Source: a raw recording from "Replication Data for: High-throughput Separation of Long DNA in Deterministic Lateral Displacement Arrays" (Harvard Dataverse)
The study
The authors drive purified, dye-stained DNA by pressure through PDMS micropillar arrays (deterministic lateral displacement, designed to shift larger objects sideways while smaller ones follow the flow) and test how DNA length, concentration and flow speed affect its lateral position. No cells; passive transport.

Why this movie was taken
It is one of a set of inlet and outlet recordings of one DNA mixture at several pressures, used to measure lateral intensity distributions. The mixture is phage T4 DNA (166 kbp, 8 µg/mL) and phage lambda DNA (48.5 kbp, 24 µg/mL), fed along one side beside DNA-free buffer. Grey is widefield FITC fluorescence of YOYO-1-stained T4 DNA; YOYO-3-stained lambda DNA was filmed separately. Pillars (pitch about 18 µm, gaps 2.8 µm, row shift 1/50) are unstained. Outlet region, 200 mbar, about 1400 µm/s in the gaps, flow inferred bottom to top. 10x, 1.6 µm/pixel; 148 frames, 101.7 ms apart, 0 to 14.96 s, exposure 100 ms. Flow covers several pillar pitches per frame, so moving DNA is blurred and apparent pattern motion can be aliased. Flow start time is unknown.

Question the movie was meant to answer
Where across the array does the T4 DNA lie at the outlet at this pressure, and how steady is that over time?

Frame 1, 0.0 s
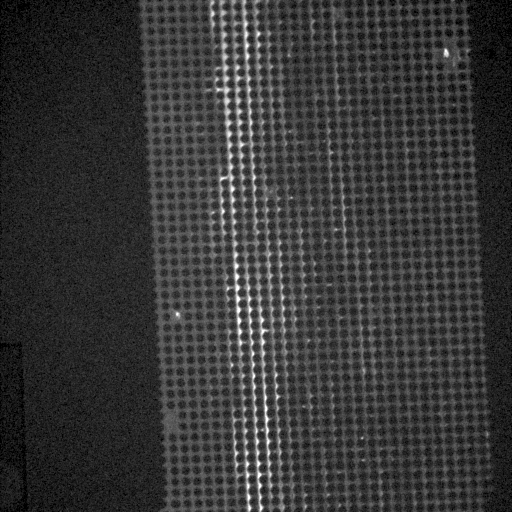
This is a sorting device for DNA rather than a living system: long phage T4 molecules, stained with YOYO-1, are pushed through a forest of pillars. At rest, each 166 kbp molecule forms a loose coil a few micrometres across, comparable to the 2.8 µm gaps. A rigid particle above a critical size, probably well under 1 µm for this geometry, is bumped along the tilted pillar lanes, whereas smaller ones zigzag with the flow. DNA is soft, however. At about 1400 µm/s, shear probably stretches coils faster than they relax, so their effective size may change. Neighbouring coils, including the unseen lambda DNA, may also interact at this concentration. The experiment asks where T4 ends up, and how steadily.

Flow is already established. T4 DNA is concentrated in about three to five adjacent lanes, roughly a quarter to a third of the way across the array, with fainter streaks deeper in, so the band is neither spread evenly nor pressed against a wall. Individual lanes brighten and fade along their length, and short bright bridges between pillars suggest DNA crossing lanes or caught on posts. The 100 ms exposure blurs molecules into continuous streaks. Isolated bright spots may be stuck DNA; the weak glow in every gap could be free dye, dilute DNA or background.

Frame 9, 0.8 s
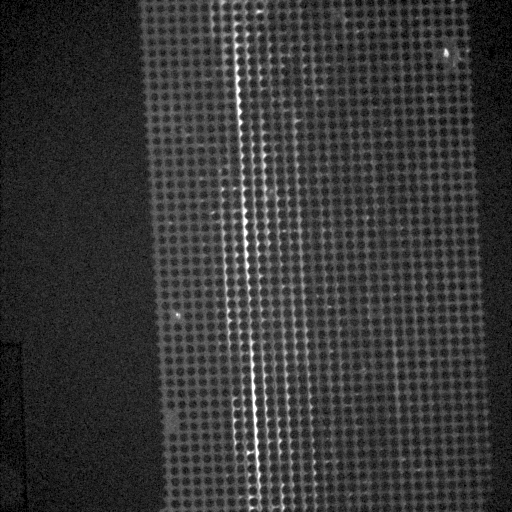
The T4 band is holding its place across the array, but DNA within it is being reshuffled between lanes. Several comparably bright lanes have given way to one dominant lane with fainter neighbours. Its bright stretches advanced downstream over successive frames at roughly 1.0 to 1.2 mm/s, a little below the stated gap speed, which supports the inferred flow direction, allowing for aliasing. A faint streak deeper in the array also moved downstream and left view.

At this speed the field empties in under a second, so most moving DNA here is newly arrived. Probably T4 enters unevenly, as dense stretches or small groups of molecules, rather than the band itself shifting. The dense stretch stays in one lane for dozens of rows, as bumping predicts, but a zigzagging molecule would cross only about once per 50 rows, so this alone cannot settle the mode.

The two isolated bright spots have not moved, so they are probably adsorbed DNA or debris. Bridges at the band edge flicker, perhaps from brief snagging.

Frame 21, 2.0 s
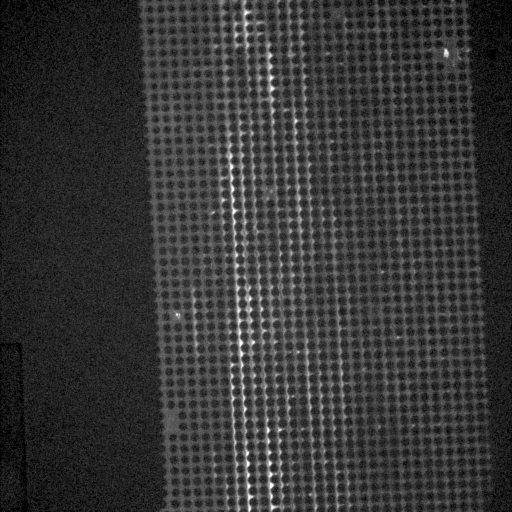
The dense T4 stretch has washed through and sparser groups have replaced it, so the outlet band is steady in overall position but not in internal make-up. The trailing end of the dominant lane swept out downstream by about 1.4 s, at roughly 1 mm/s, supporting the view of an uneven DNA supply rather than a lasting preference for one lane. T4 is now shared among more lanes, with new bright stretches on the side nearer the left wall and fainter ones extending deeper into the array.

One short streak travelled outside the main band, several lanes nearer that wall, at about the same speed. Individual molecules or small clusters can therefore stray laterally, perhaps because coil stretching and orientation vary their effective size, or because they entered at different positions.

Correction: not all bridges are brief snags. At least one at the band edge stayed at the same pillar throughout, probably adsorbed DNA or a local obstruction.

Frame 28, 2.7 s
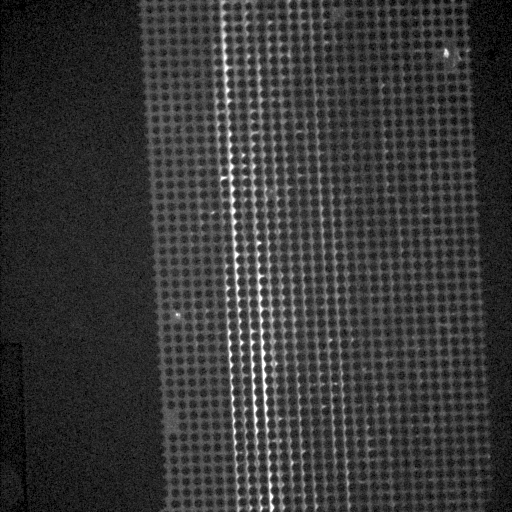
A new dense supply of T4 DNA is filling the array, concentrating the band again without moving it sideways. The brightest lane, near the band's wall-side edge, already held DNA at 2.0 s and brightens along its length. From about 2.5 s a second bright stretch advances from upstream about two lanes deeper at roughly 1 mm/s, so by 2.7 s three or four lanes are bright in the upstream half. This continued feeding of one lane leaves open a preferred path as well as uneven supply.

The stray streak nearer the wall kept to its own lane and left downstream by 2.7 s, but it did not keep its speed. It slowed from about 1.1 mm/s in mid-field to about 0.7 mm/s over its last few rows, and its streak shortened to match. A molecule that drifts across its lane, from the fast mid-gap flow toward the slow flow beside the pillars, would do this on its way to a zigzag step, so keeping to one lane need not mean bumping.

The band falls off sharply toward the near wall but fades gradually deeper in. Molecules may follow a range of paths because their coils differ in stretching or snagging, though without the inlet profile an uneven feed fits equally well.

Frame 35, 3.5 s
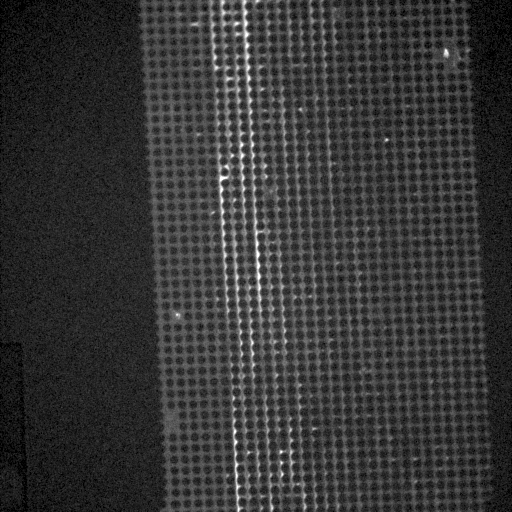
The dense T4 supply seen at 2.7 s has washed downstream, and a thinner one is replacing it, so the band again changes in content while its position holds. T4 filled about four lanes most strongly around 2.8 to 3.1 s. By 3.4 s sparser, ragged stretches were entering from upstream, and now the brightest DNA lies mainly in the downstream half. The lanes that were bright upstream at 2.7 s are the ones bright downstream now, so most T4 kept to its lane for dozens of rows. The shift of brightness between lanes at the outlet therefore needs no sideways jump here.

One faint object just outside the band's wall-side edge does appear to step sideways. It ran at roughly 0.8 to 0.9 mm/s in mid-field, slowed to 0.3 mm/s or less as it shortened into a compact fleck, and at 3.5 s lies as a bridge into the next lane deeper. A molecule that follows the streamlines of a zigzag path should slow like this beside a pillar before crossing. Some compact flecks are therefore probably slow molecules near pillars rather than trapped ones, although others, including one deep in the array, may be briefly held. The wall-side bridge remains at its pillar, supporting adsorbed DNA or an obstruction there.

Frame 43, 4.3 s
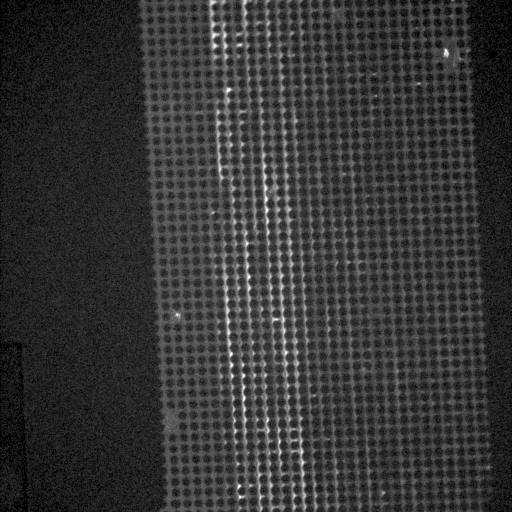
The T4 band has broadened without leaving its place: its wall-side edge holds, but DNA first concentrated in two to four lanes is now shared among about six, with more of it a few lanes deeper. The dense stretch moved into the downstream half by 3.6 s and had mostly left by 3.8 s, and the supply that followed was spread over more lanes. Arrival through different lanes therefore explains most of the broadening.

Some DNA probably also changes lane within view. In the wall-side lane, bright DNA repeatedly stops at one pillar row with a bright bridge toward the next lane inward, at 3.5, 4.0 and 4.2 s. The repeat at one site suggests a local obstruction or adsorbed DNA diverting the flow, although a zigzag step of a shared streamline could look alike. This qualifies my earlier view that no sideways jumps are needed.

One deep fleck stayed put from 3.5 to 3.6 s and was gone by 3.8 s, supporting brief trapping on a post.

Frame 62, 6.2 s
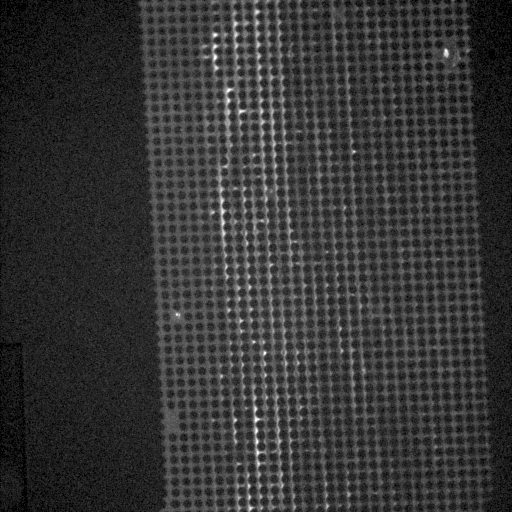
The T4 band keeps its position while its supply keeps pulsing: dense stretches repeatedly fill the wall-side lanes between 4.6 and 5.6 s, then give way to a thinner, patchier supply by 6.2 s. The wall-side edge still holds, so uneven feeding changes the band's content more than its location.

The lane change suspected earlier now looks stronger. Bright DNA in the wall-side lane again meets a short bridge inward at the same pillar row at 4.6, 4.9, 5.3 and 5.9 s. Over this interval that lane is about a fifth dimmer just downstream of the row, while the next lane deeper is brighter there. At 6.2 s the bright path visibly bends across into the deeper lane. Part of each stretch is thus probably steered inward at a fixed site, such as adsorbed DNA or a partly blocked gap, while the rest continues straight. DNA in the original lane farther downstream at 6.2 s was already ahead in that lane a frame earlier, so it is not DNA coming back. An inward step is also the direction a zigzagging molecule would take, but zigzagging alone would not favour one pillar in one lane.

Faint T4 streaks also run roughly ten lanes deeper at 5.9 and 6.2 s, so a small fraction follows distinctly different paths, whether from varying coil shape or entry position.

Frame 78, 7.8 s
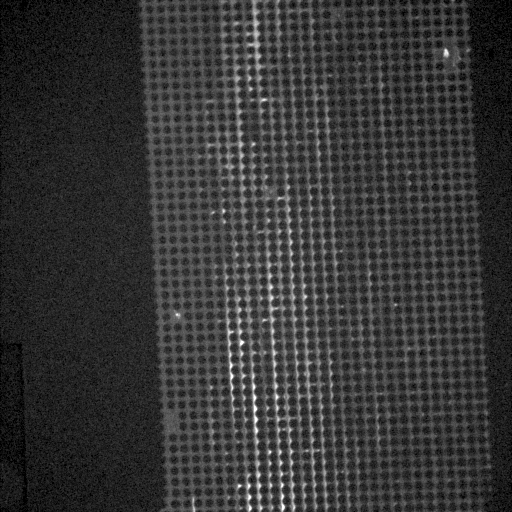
The T4 supply goes through another narrow-then-broad cycle while the band's wall-side edge stays almost fixed. A dense stretch concentrated in one lane, about two lanes inside that edge, dominates the upstream half at 6.7 s and the downstream half by 7.0 s. It travels at roughly 1.3 mm/s and stays in its lane for about 20 rows. Thinner supply follows, and by 7.8 s new DNA is entering through about eight lanes, extending several lanes deeper than the earlier core. Until about 7.4 s the T4 in view is at its sparsest, roughly two thirds of its level at 5 s.

Since the deeper lanes already carry DNA in the upstream half, the broadening is inherited from farther upstream rather than created in view. That fits either molecules displaced by different amounts, through varying stretch or crowding, or an uneven feed.

Strays occur on both sides. A faint one, three lanes outside the wall-side edge, crosses the whole field between 6.5 and 7.0 s in one lane at a steady 1.5 mm/s; a short streak enters even nearer the wall at 7.8 s, and a fainter one ran deep in the array at 7.3 s. The bridge at the wall-side edge persists, but this interval adds no clear test of the proposed inward diversion.

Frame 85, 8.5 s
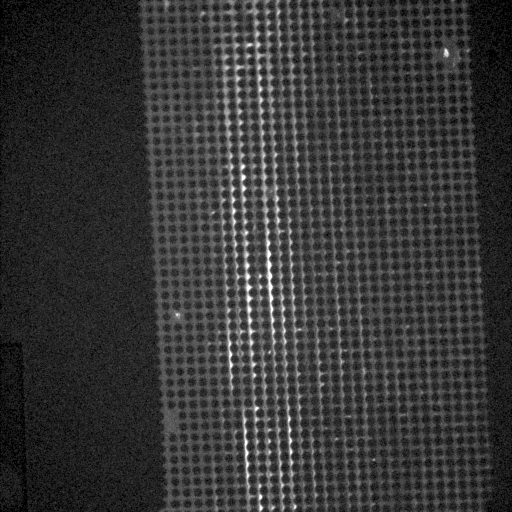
A single stray T4 object gives the clearest view yet of transport: it crosses almost the whole field in one lane, about two lanes from the near wall, between 7.8 and 8.4 s. Each streak is about as long as the distance moved per frame, and successive streaks join nearly end to end. It is therefore probably a compact molecule or small cluster smeared by the exposure, travelling at about 1.3 mm/s. Its progress confirms the inferred flow direction and speed with little room for aliasing.

It stays in that lane for over 40 rows, and its speed barely changes. A zigzagging object would be expected to change lane about once in 50 rows and to slow beside the pillars before doing so, as the stray at 2.5 s did. Steady speed therefore favours bumping more strongly than lane-keeping does, though one object cannot prove it.

Meanwhile the main band narrows again as the total supply roughly doubles from its low: the broad supply leaves downstream, and dense T4 fills two lanes about two apart, with weaker neighbours. Its wall-side edge holds, which again points to pulsed supply rather than a drifting band. Faint deep streaks persist.

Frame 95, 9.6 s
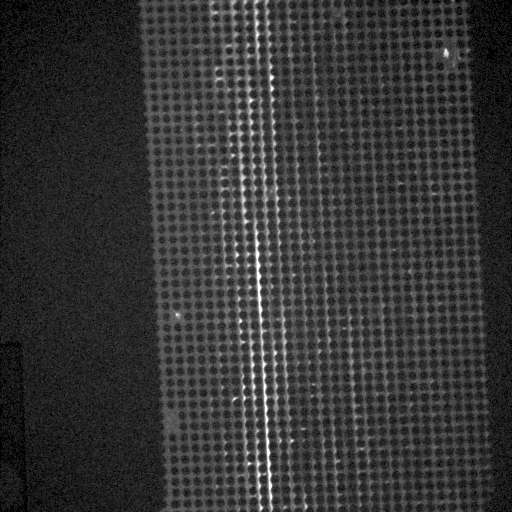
T4 supply becomes concentrated into a single lane while the band as a whole stays put. The two dense lanes of 8.5 s wash downstream, and by 9.1 s a thinner supply is spread over several lanes. From 9.3 s dense DNA enters through two adjacent lanes, and the deeper one then dominates. Between 9.4 and 9.6 s its leading end advances at about 1.3 mm/s, near the stated gap speed.

This bright stretch now covers about 24 rows, over 0.4 mm, and is still entering. Even a fully extended T4 molecule (roughly 60 to 70 µm) plus one exposure's travel would cover only about half of that, so it is probably a train of many molecules or a connected cluster. Crowding or entanglement upstream might gather DNA this way, but uneven feeding could too.

The wall-side edge becomes patchy in the upstream half, so its steadiness is approximate: the outermost lanes can empty briefly. Two lanes outside that edge, a faint molecule that entered at 8.9 s slows from about 0.9 to 0.5 mm/s as it nears the downstream end, as if drifting toward the slow flow beside the pillars. Short bridges persist at the edge, but do not clearly test the proposed diversion.

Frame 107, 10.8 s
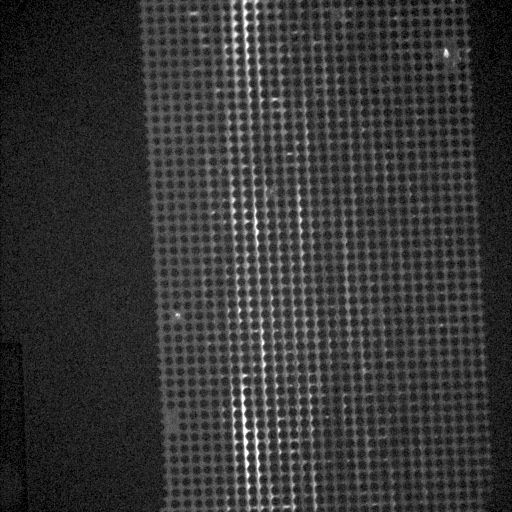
The outlet band stays in place while one lane carries a long run of dense T4 DNA, then the supply thins and the next stretch arrives nearer the wall. The lane dominant at 9.6 s stays bright to about 10.4 s, longer than the roughly 0.6 to 0.8 s needed to cross the field, so DNA kept arriving along it, with some contribution from its neighbours. At about 1.2 to 1.3 mm/s, that is a train of a millimetre or more, far beyond a single molecule. A favoured path or clustering upstream could produce this, as could an uneven feed.

By 10.6 s the dense part lies mainly downstream, with a weaker, broader supply behind it. At 10.8 s a new stretch fills two upstream lanes, the brighter about two lanes wall-side of the earlier one. Dense T4 therefore shifts among a few lanes without dragging the whole band.

The new stretch ends sharply at an inter-lane bridge, either its advancing front or DNA caught on a pillar; one frame cannot tell. Faint deeper streaks persist.

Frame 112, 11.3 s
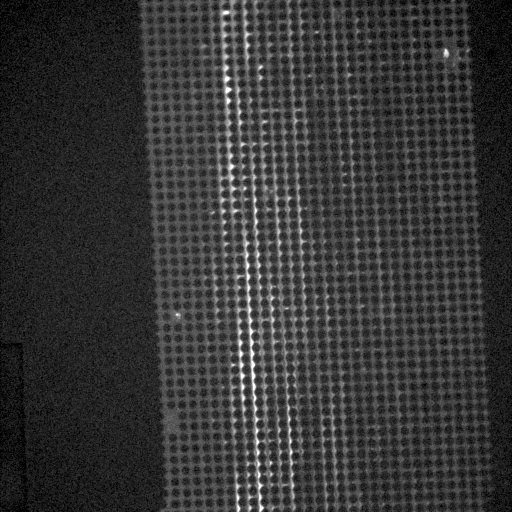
The T4 supply arrives as two successive dense groups in neighbouring lanes, while the band as a whole stays put. The sharp end seen at 10.8 s was an advancing front, not DNA caught on a pillar: it moved downstream in every frame and neared the end of the field by 11.1 to 11.2 s, at about 1.3 mm/s, close to the gap speed, and slower over the last rows. It kept to its lane for more than 25 rows. That is consistent with bumping, but still short of the 50 or so rows that would exclude zigzagging.

A second dense stretch enters from about 11.0 s, roughly one lane deeper, and by 11.3 s fills the upstream half, with a weaker partner beside it. The first group's remnant is now patchy downstream, near the band's wall-side edge. The groups entered view already in different lanes, so their offset arose upstream, probably from uneven feeding or lane-dependent clustering. Weaker DNA also arrives several lanes deeper, and the wall-side bridge persists, again supporting adsorbed DNA.

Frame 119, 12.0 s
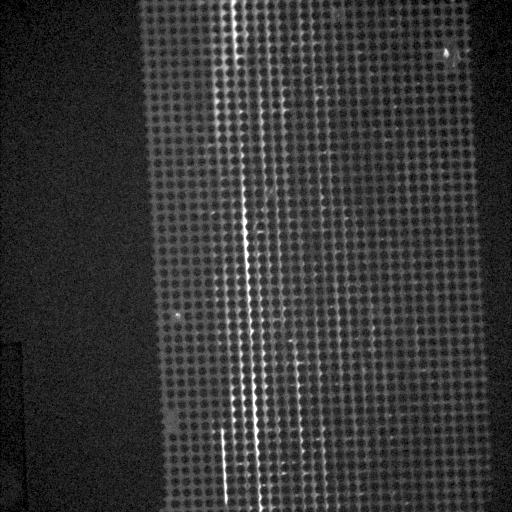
T4 DNA now arrives as two successive dense groups in the same lane, with a short gap between them. The group entering at 11.3 s fills nearly the whole field by 11.6 s. Its trailing end then moves downstream, while a second group's front follows about 0.25 to 0.3 mm behind at roughly 1.2 mm/s, a little below the stated gap speed. By 12.0 s the second group spans nearly 30 rows and is still entering, so it is again probably a train of many molecules. Reuse of one lane strengthens the case for a favoured path or a repeating entry point, without separating the two.

A stray T4 object enters about three lanes wall-side of this lane, first at the upstream edge at 11.9 s. Its sharp streak, about seven rows long, is close to one exposure's travel, so it is probably a compact molecule or small cluster.

Weaker DNA continues in the neighbouring and deeper lanes, and the band as a whole stays in place.

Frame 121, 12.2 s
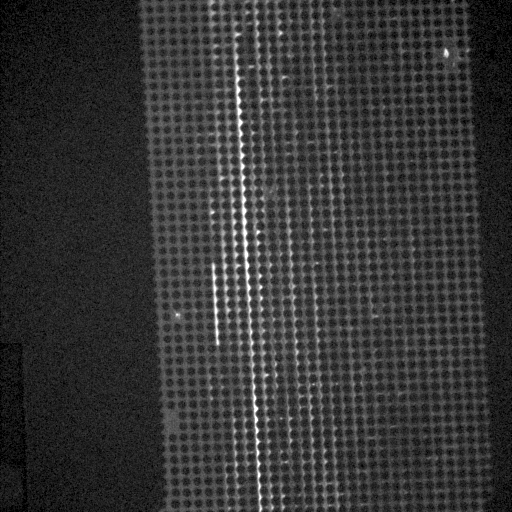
T4 DNA keeps feeding into the same lane, so the second dense group now fills most of the field and is still entering, while the first has left downstream. The train covers at least 40 rows, roughly 0.7 to 0.8 mm, with no visible lane change, far longer than one stretched T4 molecule plus its exposure blur. Its ragged leading end advances unevenly, averaging roughly 0.9 mm/s, slower than other fronts. Perhaps DNA at the front snags or spreads out, although a fading edge is hard to place.

The stray object, still three lanes wall-side, serves as a cleaner speed marker. Its successive streaks meet end to end, giving about 1.3 to 1.4 mm/s, as expected for a compact molecule or small cluster moving freely. It has stayed in its lane for over 20 rows, consistent with bumping but too short to exclude zigzagging.

Weaker DNA still occupies neighbouring and deeper lanes, so the band's overall position remains steady.

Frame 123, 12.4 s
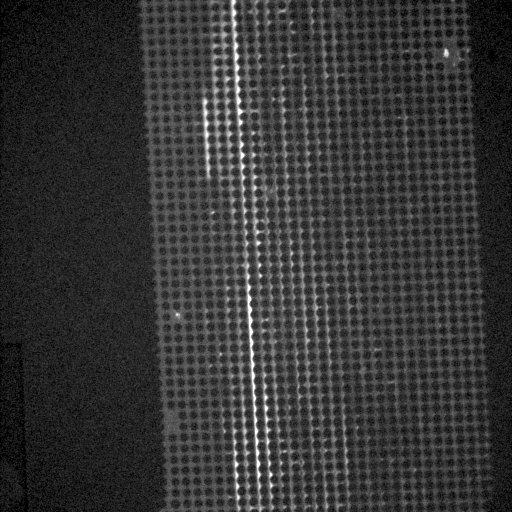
The T4 supply is broadening again: DNA still runs along the preferred lane across the whole field, but new dense stretches are entering beside it. One lane deeper, a front seen at the upstream edge at 12.3 s advances about seven rows by 12.4 s, roughly 1.2 mm/s. Another stretch enters two lanes wall-side, and a fainter one about eight lanes deeper. All arrive already separated, so this spread arose upstream, through uneven feeding or differing displacement.

The long train now contains a dimmer middle stretch between denser ends, consistent with many molecules packed unevenly. Its leading end has left the field, so its apparent slowness cannot be tested further.

The stray object moved about 15 rows at 1.3 to 1.4 mm/s, still three lanes wall-side of the train. It has now kept its lane for roughly 35 to 40 rows, which strengthens the case for bumping without excluding zigzagging. The band's overall position remains steady.

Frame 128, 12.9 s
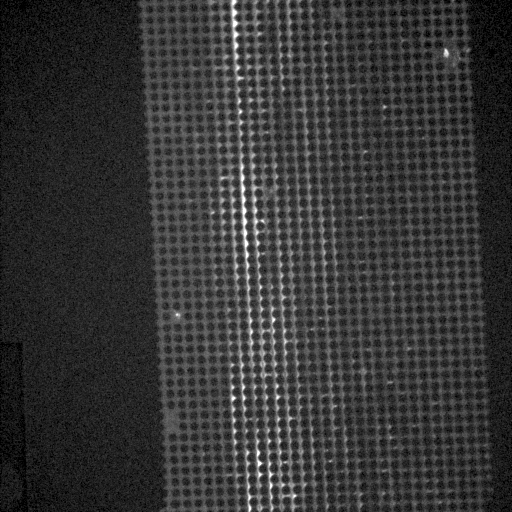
T4 DNA passes from one long train to a more divided supply, while the band stays where it was. The preferred lane stays bright across nearly the whole field until 12.7 s. By 12.8 s its dense DNA has split into two stretches with a gap of about six or seven rows, and the gap moves downstream at roughly 1.2 to 1.4 mm/s. The lane is therefore still carrying DNA in pulses. In the upstream half T4 is now shared among about five or six lanes, already separated as they enter, again pointing to a difference arising upstream.

The stray object left at about 12.6 s, having crossed nearly the full 45 or so rows in its lane. With the similar stray at 8.5 s, that favours bumping, still without proving it.

One lane deeper than the train, a bright bridge recurs at the same row from 12.4 to 12.8 s, and that lane dims just downstream. DNA may be snagging or stepping sideways at a fixed site, perhaps near adsorbed material. Brief flecks deep in the array suggest a few molecules held momentarily on posts.

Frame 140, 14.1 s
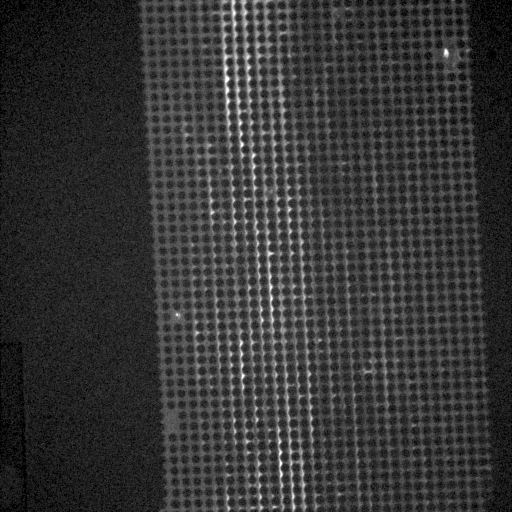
The T4 supply shifts from one dominant lane to a broad, shared band, while the band's centre barely moves. The preferred lane's remaining dense DNA leaves downstream by about 13.3 to 13.5 s, as new dense stretches arrive in two or three neighbouring lanes. By 14.1 s T4 occupies roughly eight lanes, without one dominating.

From about 13.1 to 13.4 s, DNA also begins to enter one to three lanes outside the usual wall-side edge and keeps arriving there, which qualifies my earlier description of that edge as nearly fixed: weaker DNA can extend past it. One lane nearer the wall still, a faint stray crosses the whole field between 13.4 and 14.0 s at a steady 1.4 mm/s, keeping to its lane like the earlier steady strays. Because these lanes are already separated as they enter, uneven feeding or differing displacement upstream remains the likeliest cause.

In one core lane, bright DNA ends at the same pillar row at 13.5 and 14.1 s, yet runs straight through at 13.7 s. Any obstruction there is therefore not a permanent block. Intermittent snagging or a sideways step is possible, but chance positions of passing stretches could look alike.

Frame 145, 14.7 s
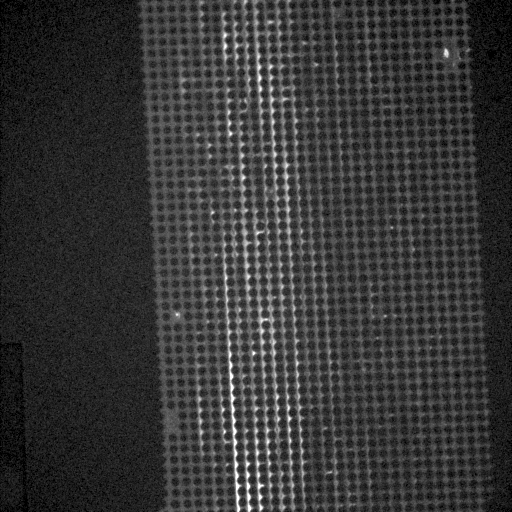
T4 supply swings back toward the wall side of the outlet band without moving the band itself. The dense stretches that were upstream at 14.1 s wash downstream in their lanes, while a new one enters about five lanes nearer the wall. Its front advances at roughly 1.0 to 1.2 mm/s between 14.3 and 14.7 s, a little below the gap speed, and it now spans about 20 rows, again too long for one molecule. Several weaker lanes enter beside it, and sparse DNA persists two to three lanes farther toward the wall, so the spread still arises upstream.

In the downstream half, a bright inter-lane bridge stays at one pillar from 14.3 to 14.6 s, then fades. Free DNA would travel over 0.3 mm in that time, so a molecule was probably snagged there and then released or stretched out, although repeated snagging could look alike. Another bridge upstream holds its place from 14.6 to 14.7 s.

Near the recording's end, T4 still lies off-centre toward the near wall: steady in position, unsteady in lane-by-lane content.

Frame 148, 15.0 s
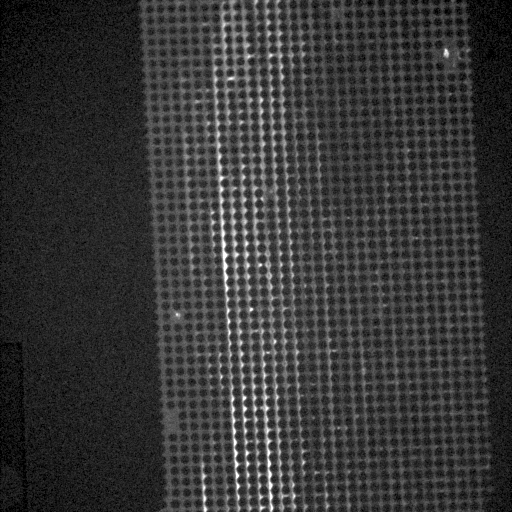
Dense T4 DNA continues along the wall-side lane it was entering at 14.7 s, forming another long train while the band holds its place to the end of the recording. Its front averages roughly 0.9 mm/s and slows toward the downstream end. By 15.0 s it covers about 40 rows, roughly 0.7 mm, too long for one molecule. Neighbouring lanes stay populated, and a new stretch enters about three lanes nearer the wall, so lane-by-lane supply is still changing.

In the core, bright DNA partly outlines one pillar from 14.7 to 14.9 s and is gone by 15.0 s. Free DNA would move nearly 0.3 mm in that time, so a molecule was probably draped around the post and then slipped off.

Over 15 s, T4 stayed mainly about a quarter to just under half of the way across from the near wall, with weaker strays on both sides. The strays that crossed at steady speed favour bumping, whereas other molecules slowed beside the pillars as zigzagging ones should, so T4 probably moves in both ways here. Only inlet and lambda recordings can separate displacement from uneven feeding.

